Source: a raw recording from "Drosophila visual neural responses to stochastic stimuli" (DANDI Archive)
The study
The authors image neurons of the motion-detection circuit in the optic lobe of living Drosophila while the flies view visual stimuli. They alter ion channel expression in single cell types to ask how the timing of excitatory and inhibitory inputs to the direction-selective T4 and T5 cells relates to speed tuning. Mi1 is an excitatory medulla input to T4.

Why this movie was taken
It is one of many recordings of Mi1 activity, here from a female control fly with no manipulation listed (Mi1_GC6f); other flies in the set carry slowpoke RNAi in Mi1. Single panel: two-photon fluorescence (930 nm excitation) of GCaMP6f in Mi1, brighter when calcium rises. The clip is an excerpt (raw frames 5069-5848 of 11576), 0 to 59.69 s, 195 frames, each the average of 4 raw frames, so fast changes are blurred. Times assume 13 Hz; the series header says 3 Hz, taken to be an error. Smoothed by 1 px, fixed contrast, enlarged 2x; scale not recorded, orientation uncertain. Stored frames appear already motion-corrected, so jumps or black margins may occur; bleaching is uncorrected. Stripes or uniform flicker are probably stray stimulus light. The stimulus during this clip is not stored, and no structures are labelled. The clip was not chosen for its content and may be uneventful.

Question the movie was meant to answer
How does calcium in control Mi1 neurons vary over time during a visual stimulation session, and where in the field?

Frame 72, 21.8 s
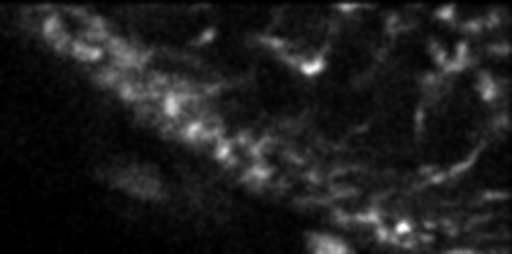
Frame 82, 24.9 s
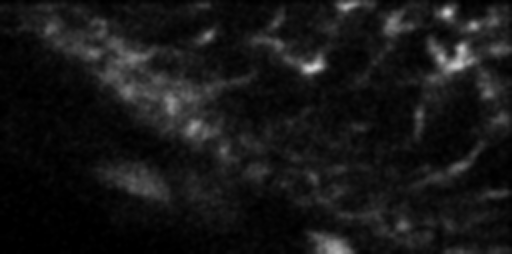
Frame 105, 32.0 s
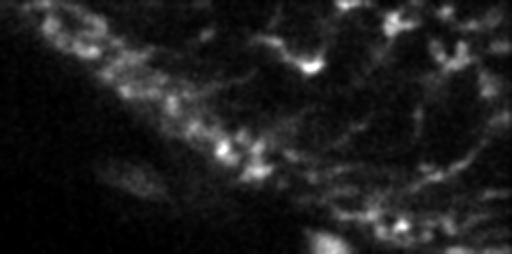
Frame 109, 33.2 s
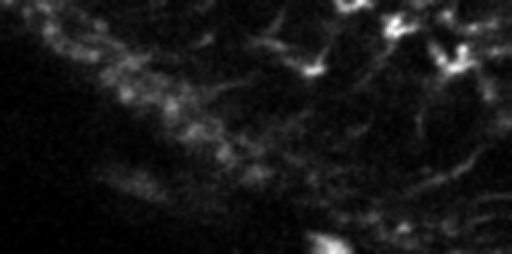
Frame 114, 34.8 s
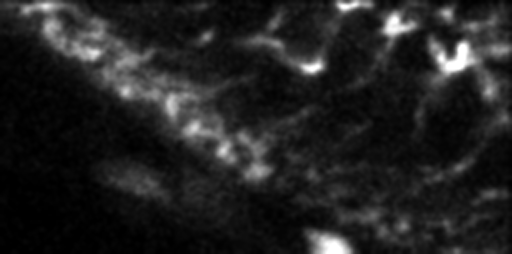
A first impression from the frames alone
A fixed sharp border separates two band segments that load calcium independently. Frames show the middle stretch loaded while the stretch just below it is nearly empty at 15.1-16.6, 24.3 and 53.8-55.4 s, with the edge at the same varicosities each time. Both sides light together at 13.5, 21.8 and 56.0 s, and the lower side dominates at 32.0 and 40.0 s, so weak expression below the border is excluded. Mi1 is known to be roughly one cell per column. I infer that the border is where neighbouring Mi1 arbors meet, and that Mi1 calcium is little shared between neighbours even inside a continuous-looking layer. A stimulus edge should not keep returning to the same varicosity unless the stimulus repeats.

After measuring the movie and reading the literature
Sharp calcium borders with ten-second rhythm
In one fly, a continuous-looking layer of Mi1 nerve-cell branches is divided by fixed sharp borders into blocks whose calcium rises at different times, probably one or two cells each, and the slow part of these changes repeats about every ten seconds, probably because the visual stimulus does.

Mi1 cells carry light-increment signals to T4, about one cell per medulla column. Here a band of Mi1 arbors looks continuous, and the first reader saw a sharp border in it that returned to the same varicosities.

First, what could not be tested: no sparse label, stimulus log or receptive field is available, so neither cell identity nor stimulus is proved, and the strong block pattern comes from one fly, in 2 recordings.

The border is real. The middle stretch exceeds the lower one in the seven named frames checked (for example 1.46 against 0.56 in frame 54), both are high at 45 and 72, and the lower leads at 105 and 131. In 31 frames with a strong difference, the edge stays within 2.6 px SD. In a held-out test, 5 of 7 borders chosen in the first half persist in the second, this one included. Averaging and smoothing would blur such a step, not make it.

It is one of several borders. With the five secure ones, block lengths are 74, 138, 68 and 134 px; two further splits that would make the spacing near-regular are weak. So a block may hold one cell or two. Block maps in the fly's second recording follow neurites to the deeper arbor, as cells would. In the main movie the links outside the band are few among 56 uncorrected tests, and one arbor links to two blocks. I put cell or column borders at 70%.

"Independent" is too strong: the two sides correlate at 0.61 and fast changes are largely common. Whether calcium passes between cells is untested.

The reader also argued that a stimulus edge would not keep returning unless the stimulus repeats. Something does repeat. The residual signal peaks at 0.100 Hz; folding at 10 s gives cycle r 0.64, and far less at periods beyond 9.5-10.5 s. The rhythm exceeds AR1 surrogates in 8 of 8 residual block signals, 7 of 8 raw ones, and in the overall signal of 6 of 6 movies from 5 flies. A common stimulus cycle is the likeliest cause (75%). Against a full account: amplitudes vary between cycles, blocks 4 and 7 repeat poorly, and phase differs between blocks here but hardly in other movies. Why is unknown.

The other four flies show no equally large, strong blocks, and their held-out borders pass in 0 of 11 to 10 of 14, perhaps partly from motion. A suspected gain change with state vanished in log units.

The source paper could not be opened; the record is silent. Nearest in print is PMC13211874, with single-terminal Mi1 ROIs and local receptive fields. What remains is a clear functional view of an expected arrangement.

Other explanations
1. Stimulus or screen edge alone, not a cell border: about 20%. For: 10 s locking; two of the secure spacings are twice the others, as bars could give. Against: second-recording block maps follow neurites. A bar grid cannot be excluded without the stimulus.
2. Slow states of Mi1 cells independent of the stimulus as the main source: about 20%. For: plateaus of about 1-5 s, cycle-to-cycle variation, one cell-sized event of about 10 s in rec_15982402 (1 event). Against: 0.1 Hz in 6 of 6 movies.
3. Smooth gradient with no step: <3% (held-out).
4. Motion, focus, expression, or processing: <5% for the main border.
Gap junctions or other sharing between cells: untestable. Blocks 2-3 correlate 0.89 and 5-6 0.84, but these pairs may be single cells.
Data handling: 4-frame averaging and 1 px smoothing blur edges and time, so they would weaken a step, not create one; fast differences across it may be lost. The single plane cannot show which arbors lie above or below. The 60 s excerpt holds six cycles, with frequency resolution near 0.017 Hz. Removing the band mean forces some negative correlation between blocks; however the raw phases also differ (blocks 2-3 at 4.6-4.7 s, blocks 5-7 at 8.9-9.6 s).

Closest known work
Nearest opened: PMC13211874 (passages): GCaMP6f in Mi1, manually selected single axon-terminal ROIs, receptive fields from 5° ternary noise bars. Same: Mi1 calcium treated as local, cell by cell. Differs: no map of borders between neighbours in passages read.
PMC12346307 (opened): Mi1 is unicolumnar; developmental anatomy, no adult activity.
PMC5435463 (opened): EM of seven columns, Mi1 as main T4 input; anatomy only.
PMC6079023 (opened): Mi1 calcium imaging under L1 activation; no neighbour comparison in the passages.
PMC8371135 (opened): varying Tm9 receptive fields; not Mi1.
PMC5991427 (title and opening only): review of columns and layers.
What is left as new: a functional picture of the borders within the band in one fly, and the unexplained phase difference between blocks.

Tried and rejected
Smooth decay with distance. Motion, saturation. Travelling wave: neighbour lags inconsistent. Aperiodic intrinsic activity as sole account: dropped after the 0.1 Hz line in 6 of 6 movies. State-dependent gain: proportional scaling only. Split of the middle stretch into two blocks: not established. Held-out borders in rec_15982857: 0 of 11. Soma matching: S1 none positive; S2 0.36 against null 0.32 for one block. Same stimulus order in both recordings of this fly: not informative.

